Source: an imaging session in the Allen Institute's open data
# In a still mouse, inhibitory neurons of visual cortex rebound after each image has gone

Show a motionless mouse the same photograph again and again, and most inhibitory neurons in its primary visual cortex barely rise while the picture is on the screen. Their largest swing comes afterwards. They dip together, then rebound together about a third of a second after the screen has returned to grey. In this session three to four of every five inhibitory cells did so, from layer 1 to the deepest level imaged. As soon as the mouse moved, the rebound faded and the same cells answered the flash itself.

The pattern was easy to see because this mouse mostly declined to do its task. It sat still for much of an hour and let 93% of its chances of reward go by. Its inhibitory cells nevertheless went on registering which picture was showing, and the changes and gaps in the stream.

## The circuit and the experiment

Cortical inhibitory neurons fall into a few families. Parvalbumin (PV) cells inhibit the cell bodies of excitatory neurons and closely track local activity. Somatostatin (SST) cells inhibit dendrites, and also other inhibitory cells. VIP cells chiefly inhibit SST cells and are recruited by arousal. Layer 1 holds further types, including the slow-acting neurogliaform cells. In this four-month-old female, all families carried the same fast calcium indicator, jGCaMP8s. They can therefore be watched side by side, but every family name attached to a cell below is a guess.

The Allen Institute imaged eight planes, each 400 µm wide, from 34 to 314 µm deep, about 11 times a second. That spans layers 1 to 3 and perhaps the top of layer 4, so "deep" here is relative. The planes held 612 cell bodies, after three possible duplicates were set aside. Activity is given as a percentage of a cell's baseline fluorescence.

One of eight natural images appeared for 0.25 s every 0.75 s. It repeated several times and then changed, and a lick after a change earned water. About 4% of flashes were omitted. Five minutes of grey screen came before and after the hour-long task, and a film closed the session. The images were the protocol's second set, which at this stage is normally no longer brand new.

The mouse reported 23 of 331 changes, and none in the last 23 minutes. It was not licking at random: it began licking after 8% of changes and 1 to 2% of repeats. It ran, meaning faster than 2 cm/s, for 9% of the task. Nearly all its successes came within 30 s of a run.

## Most cells dip and rebound after the image

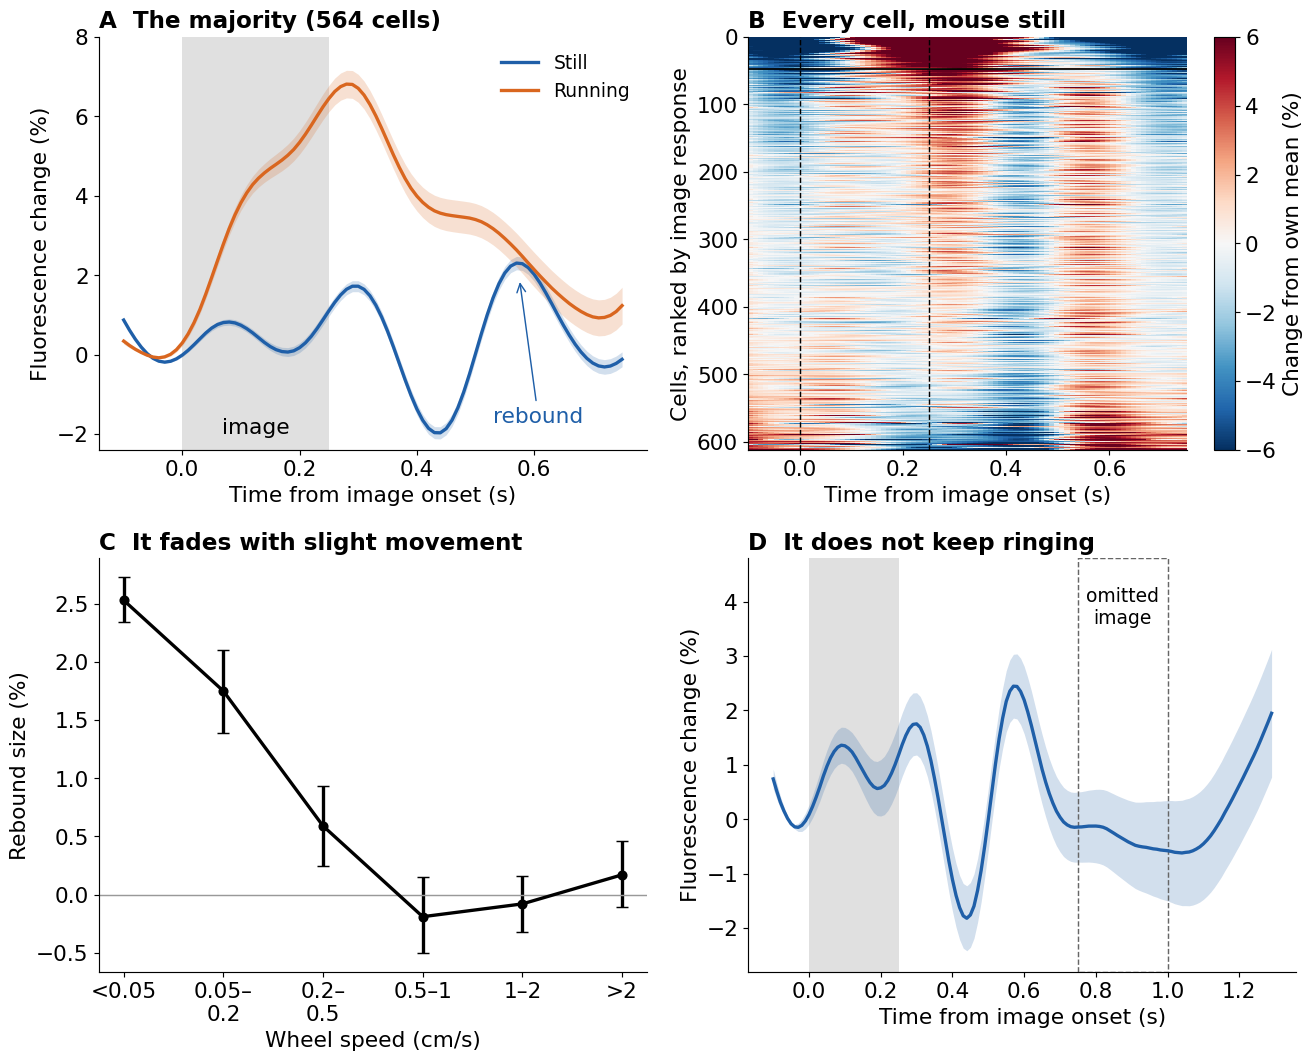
Across 1,831 repeated flashes seen in stillness, the bulk of the population traced three small peaks (panel A; the "majority" is all but 48 cells, described below). One followed image onset and one followed image offset. The third and largest had no event on the screen to go with it. Activity fell to a trough about 0.43 s after onset and rebounded to a peak at about 0.57 s.

Measured against the troughs on either side, the rebound averaged 2.3% over all cells (95% interval 2.2 to 2.5). That is small, but very widespread (panel B). It was reliable in 496 cells, and in 62 to 91% of the cells at each depth. No cell showed it when flash times were scrambled or when the image was omitted. All eight images produced it, at sizes from 1.0 to 3.6%.

The cells rebounded as a body, with peak times differing by only about 30 ms across depths. The top and bottom planes varied together from flash to flash (correlation 0.71), as they did at other moments in the cycle. The mesh of inhibitory fibres around the cells rebounded at least as strongly, and its glow could contaminate them. With that background subtracted in full, 380 cells kept a rebound, although the correlation between planes fell to 0.18.

Other work has described a visually evoked rhythm of 3 to 5 Hz in awake mouse visual cortex, which reduces the responsiveness of neurons (Einstein and colleagues, 2017). It has been tied to the loop between thalamus and cortex (Nestvogel and McCormick, 2022), though its source is disputed. The rebound follows the offset peak by just over a quarter of a second, so it may be one cycle of that process. On this guess, thalamic cells, briefly silenced after the image, would fire a burst on release and excite the whole column at once.

The evidence for a rhythm is thin, however. The spacing of the first two peaks is set by the image's duration, and no such rhythm stood out during the grey screen. When the next image was omitted, leaving room for further cycles, no clear second rebound followed (panel D). A heavily damped resonator would behave this way, but so would a delayed response to the image. Because every image lasted the same time, it is also unknown whether onset or offset starts the clock.

## Slight movement trades the rebound for an image response

During running the rebound shrank to 0.2%, indistinguishable from zero and leaving only a faint shoulder. Meanwhile the majority's response to the repeated image, meaning its rise from just before the flash, grew from 0.8% to 5.2%. Running thus changed the point in the flash cycle at which inhibitory cells were recruited, as well as how strongly.

Real locomotion was not needed (panel C). The rebound was 2.5% with the wheel at rest, 0.6% when it stirred at 0.2 to 0.5 cm/s, and absent above that. It was back 2 to 5 s after a run ended. Bright, busy cells did not simply hide it: at similar levels of overall activity it was about 2% in stillness and near zero in running. Jolting of the brain is an unlikely source for a signal that needs the animal to be motionless.

It would be tempting to call the rebound a mark of boredom, but the data do not support that. It was 2.6% in the first quarter-hour, when the mouse still worked occasionally, and 1.8% in the last. Its size on the flash before a change did not detectably predict whether the mouse would respond. It follows the animal's state over seconds. A plausible cause is the acetylcholine and noradrenaline that accompany movement, which depolarise thalamic cells and so prevent rebound bursts. Neither was measured here.

## A few cells follow every flash, while the rest hold a level for each picture

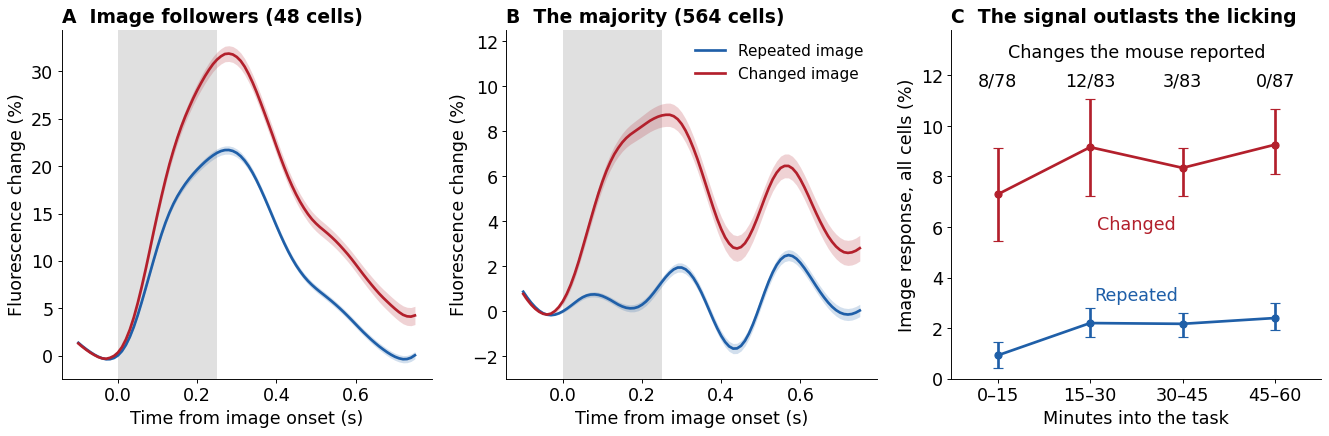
Forty-eight cells, 8% of the total, behaved quite differently (panel A). These "image followers" were picked for a response above 8% in one half of the trials. In the other half they rose by 17% to each repeated image, against under 1% in the remaining cells. They are the tail of a continuous distribution, but a distinctive tail.

Forty-one of them lay at 196 µm or deeper, where they made up 12% of cells, compared with 3% above. They were broadly tuned: the typical follower gave at least half its best response to seven of the eight images. Even so, their combined activity identified the image on 97% of held-out repeats, where chance is 12.5%.

Followers mostly sat out the rebound. Only 12 of the 48 showed it, against 484 of the other 564. Allowing for the slow decay of their calcium signal uncovered only a small one, which background glow could explain.

SST cells are one candidate. Elsewhere, SST cells in layer 4 become more active as a stimulus grows familiar, while PV cells withdraw (Hayden and colleagues, 2021). SST cells also receive little direct thalamic input, which would keep them out of a rebound that came from the thalamus. One might suppose that followers cause the dip and rebound, by inhibiting their neighbours and then letting go. But the strength of their response on a given flash did not predict the rebound that came next (correlation 0.02).

The majority were far from blind to the picture. Although they hardly rose with each flash, they settled at a level that depended on which image was repeating. The typical cell sat 12% higher for its best image than for its worst, several times the size of the rebound. Together they identified the image on over 99% of repeats, and almost as well in the grey just before a flash. Any 48 of them managed about 70%. The level built up over the first few showings and mostly faded within two seconds of a change. It could reflect sustained firing, or calcium that clears too slowly to fall between flashes.

## The cells announce changes that the mouse ignores

The majority's weak flash response applied only to repeats. When the picture changed, their response in the still mouse jumped from 0.8% to 7.3% (panel B). Followers gained a similar amount, from 17% to 25%. In all, 496 cells responded more to an image when it was a change than when the same image was a repeat, and one responded less. (The match with the rebound count is a coincidence.) With the background fully subtracted, 346 still did. The extra response was gone by the second showing.

This signal did not fade with the animal's effort (panel C). Averaged over all cells in stillness, it was 7.3% in the first quarter-hour and 9.3% in the last, when the mouse reported none of 87 changes. A readout of the population built from earlier trials detected 83% of the 134 changes that came after the last reward, at a threshold that let through 5% of repeats. The mouse's failure was therefore not for lack of a change signal in visual cortex.

The likely mechanism is adaptation. Inputs carrying the current image weaken with repetition, a new image arrives on rested inputs, and inhibitory cells pool many of them. In keeping with this, the same image shown after an omission, and so after a longer rest, drew a partly restored response of 3.3% from the majority. An added signal of surprise cannot be excluded.

## Cells that climb during a gap also prefer a blank screen

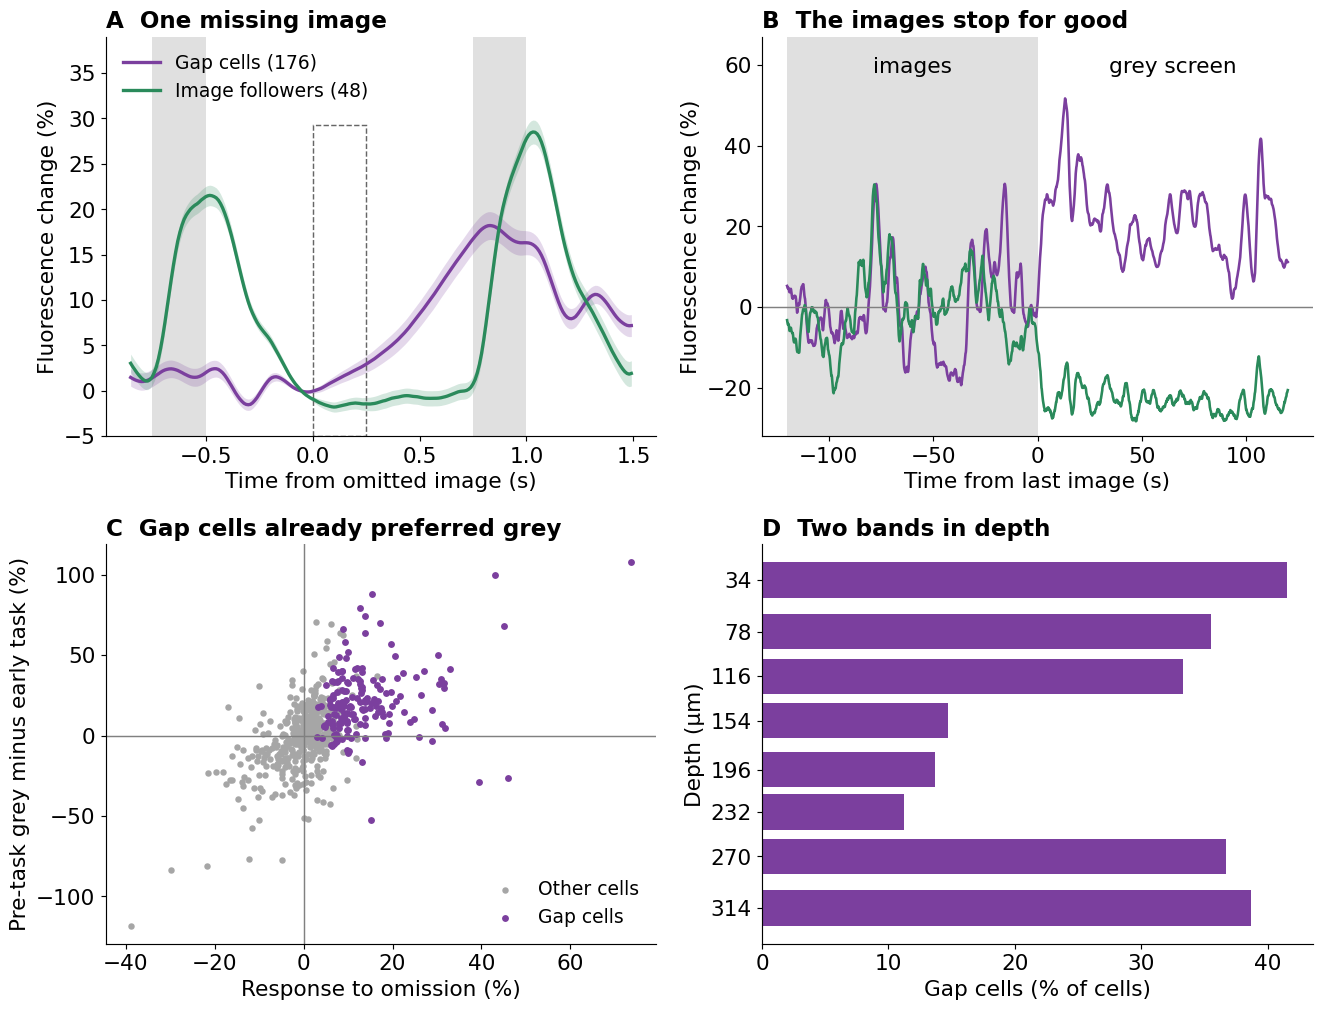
When a flash was omitted, 176 cells (29%) climbed steadily until the next image arrived, gaining about 14% (panel A). Another 61 fell. Such ramps are known in VIP cells viewing familiar images, and are largely missing with novel ones (Garrett and colleagues, 2020). In that respect this circuit treated its second image set as familiar.

A ramp of this kind can look like anticipation of the missing picture. These "gap cells", however, did not stop when there was nothing left to anticipate. After the final image, 90% of them were more active over the next two minutes of grey than over the last two minutes of the task, by 23% on average. Followers dropped by 22% (panel B), and the remaining cells split evenly.

Gap cells had also preferred grey before the day's first image. In the still periods available, under a minute on each side, 87% were more active then than early in the task. Across all cells, that early preference predicted the response to omissions (rank correlation 0.58, panel C). The simplest account is that the flashes hold these cells down, perhaps by way of the followers, and an omission lets them start back towards their resting level.

Not everything fits a fixed release from suppression. The ramp grew from 6% in the first quarter-hour to 16–19% in the second half of the task. It roughly doubled even in cells whose baseline brightness held steady. Growing familiarity and a slow change in arousal could each explain this.

Gap cells lay in two bands (panel D). They made up 36% of cells at 34–116 µm, only 13% at 154–232 µm, and 38% at 270–314 µm. The upper group gave no net response to repeated images (−0.4%), as expected of VIP or layer 1 cells. The lower group gave 1% or less, apart from a few cells that were also followers. VIP cells thin out with depth but still occur there, so the deep band could be more of them or a second family.

## Running lifts most cells and lowers a superficial minority

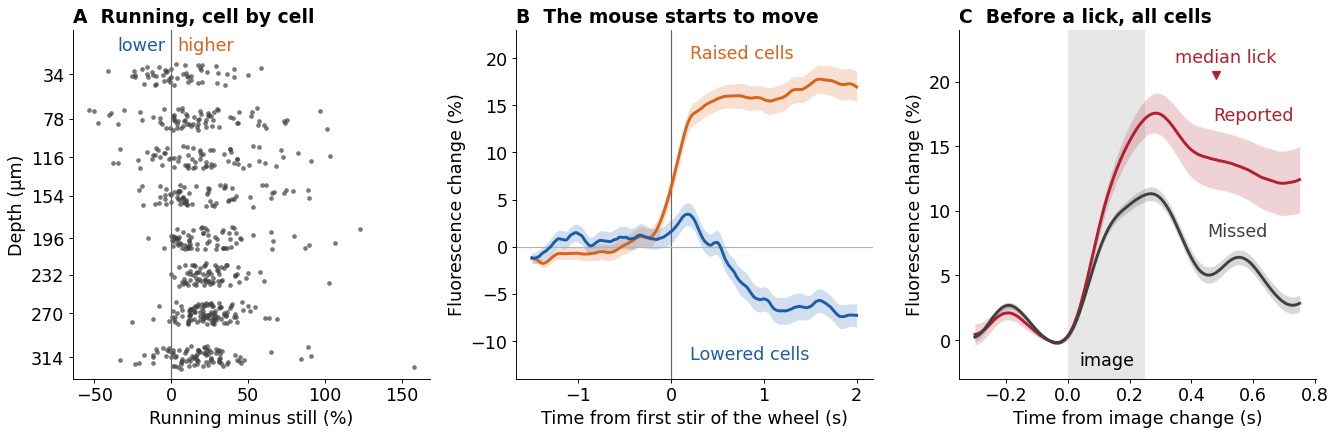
Running raised activity in 495 cells, by a median of 23%, and lowered it in 51, by a median of 13% (panel A). Each cell's effect was much the same in the two halves of the task (rank correlation 0.89). Followers and gap cells, opposed in their response to images, were both mostly raised: 42 of 48 and 156 of 176. This agrees with reports that locomotion recruits VIP, SST and PV cells alike during visual stimulation (Pakan and colleagues, 2016).

The lowered cells were unevenly placed. They included 14 of the 53 cells in the top plane, and 42 of the 266 down to 154 µm. Between 196 and 270 µm there was just one among 253. Eight more in the deepest plane are doubtful, since they fell only once background glow was subtracted. Among superficial cells, those lowered by running had about twice the rebound of those raised by it (3.6% against 1.6%). Near the surface, the cells that favour rest are thus also more caught up in the resting circuit's rebound.

A shift of focus during running could dim cells artificially, and may contribute. Of the superficial cells that brightened over the hour, 25% were lowered, against 12% of those that dimmed. But a pure shift should lower only one of these groups, and the lowering disappeared during the short runs in the closing film. Work combining imaging with gene expression has found that particular inhibitory subtypes, including PV basket cells and one VIP type, are most active in resting, oscillating states (Bugeon and colleagues, 2022). The lowered cells may belong to such types.

## Inhibitory activity rises as the mouse starts to act

In 92 movements that began away from any change or omission, the population had gained about 10% by the time the wheel clearly turned. The wheel often stirred faintly first, however. Timed from that first stir, the rise began only 0.1 to 0.2 s ahead, one or two imaging frames, and was nearly complete 0.2 s afterwards (panel B). That lead is too short to show preparation for movement. The cells that running lowers fell later, mainly between 0.5 and 1 s. The order suggests an excitatory signal tied to movement or arousal, followed by inhibition of the minority by their newly active neighbours.

The rare successful trials also carried extra activity (panel C). Activity before the change did not detectably distinguish them from misses. But 0.1 to 0.3 s after the change, ahead of a median lick time of 0.48 s, the population response was 13.8%, against 9.2% on misses from comparably active periods.

This is weak evidence of a perceptual decision. The mouse moved the wheel on 22 of its 23 successes, and misses followed by movement also had large responses (11.9%). Allowing for image, starting activity, time in the session and early wheel movement left a difference of only 2.1%, with a standard error of 1.1%. Much of the extra activity probably reflects an animal starting to move.

## What this session adds

In this mouse, the inhibitory cells of one cortical column divided the work by time. A few, mostly deep, followed every flash. Most held a level that depended on the picture, rose sharply when it changed or the animal moved, and otherwise rebounded after each flash had gone. An overlapping set rose whenever the images let up. Excitatory neighbours should therefore receive differently timed inhibition from the same picture, depending on whether the mouse has stirred in the last few seconds.

That last step is an inference, since excitatory cells and thalamus were not recorded. The measurements come from one animal on one day, with no pupil or eye measurements available. A third of the cells, mainly superficial ones, changed baseline brightness by more than 20% over the hour, probably from drifting focus; about two thirds did once background was removed. The comparisons made within seconds are therefore firmer than the trends across the session.

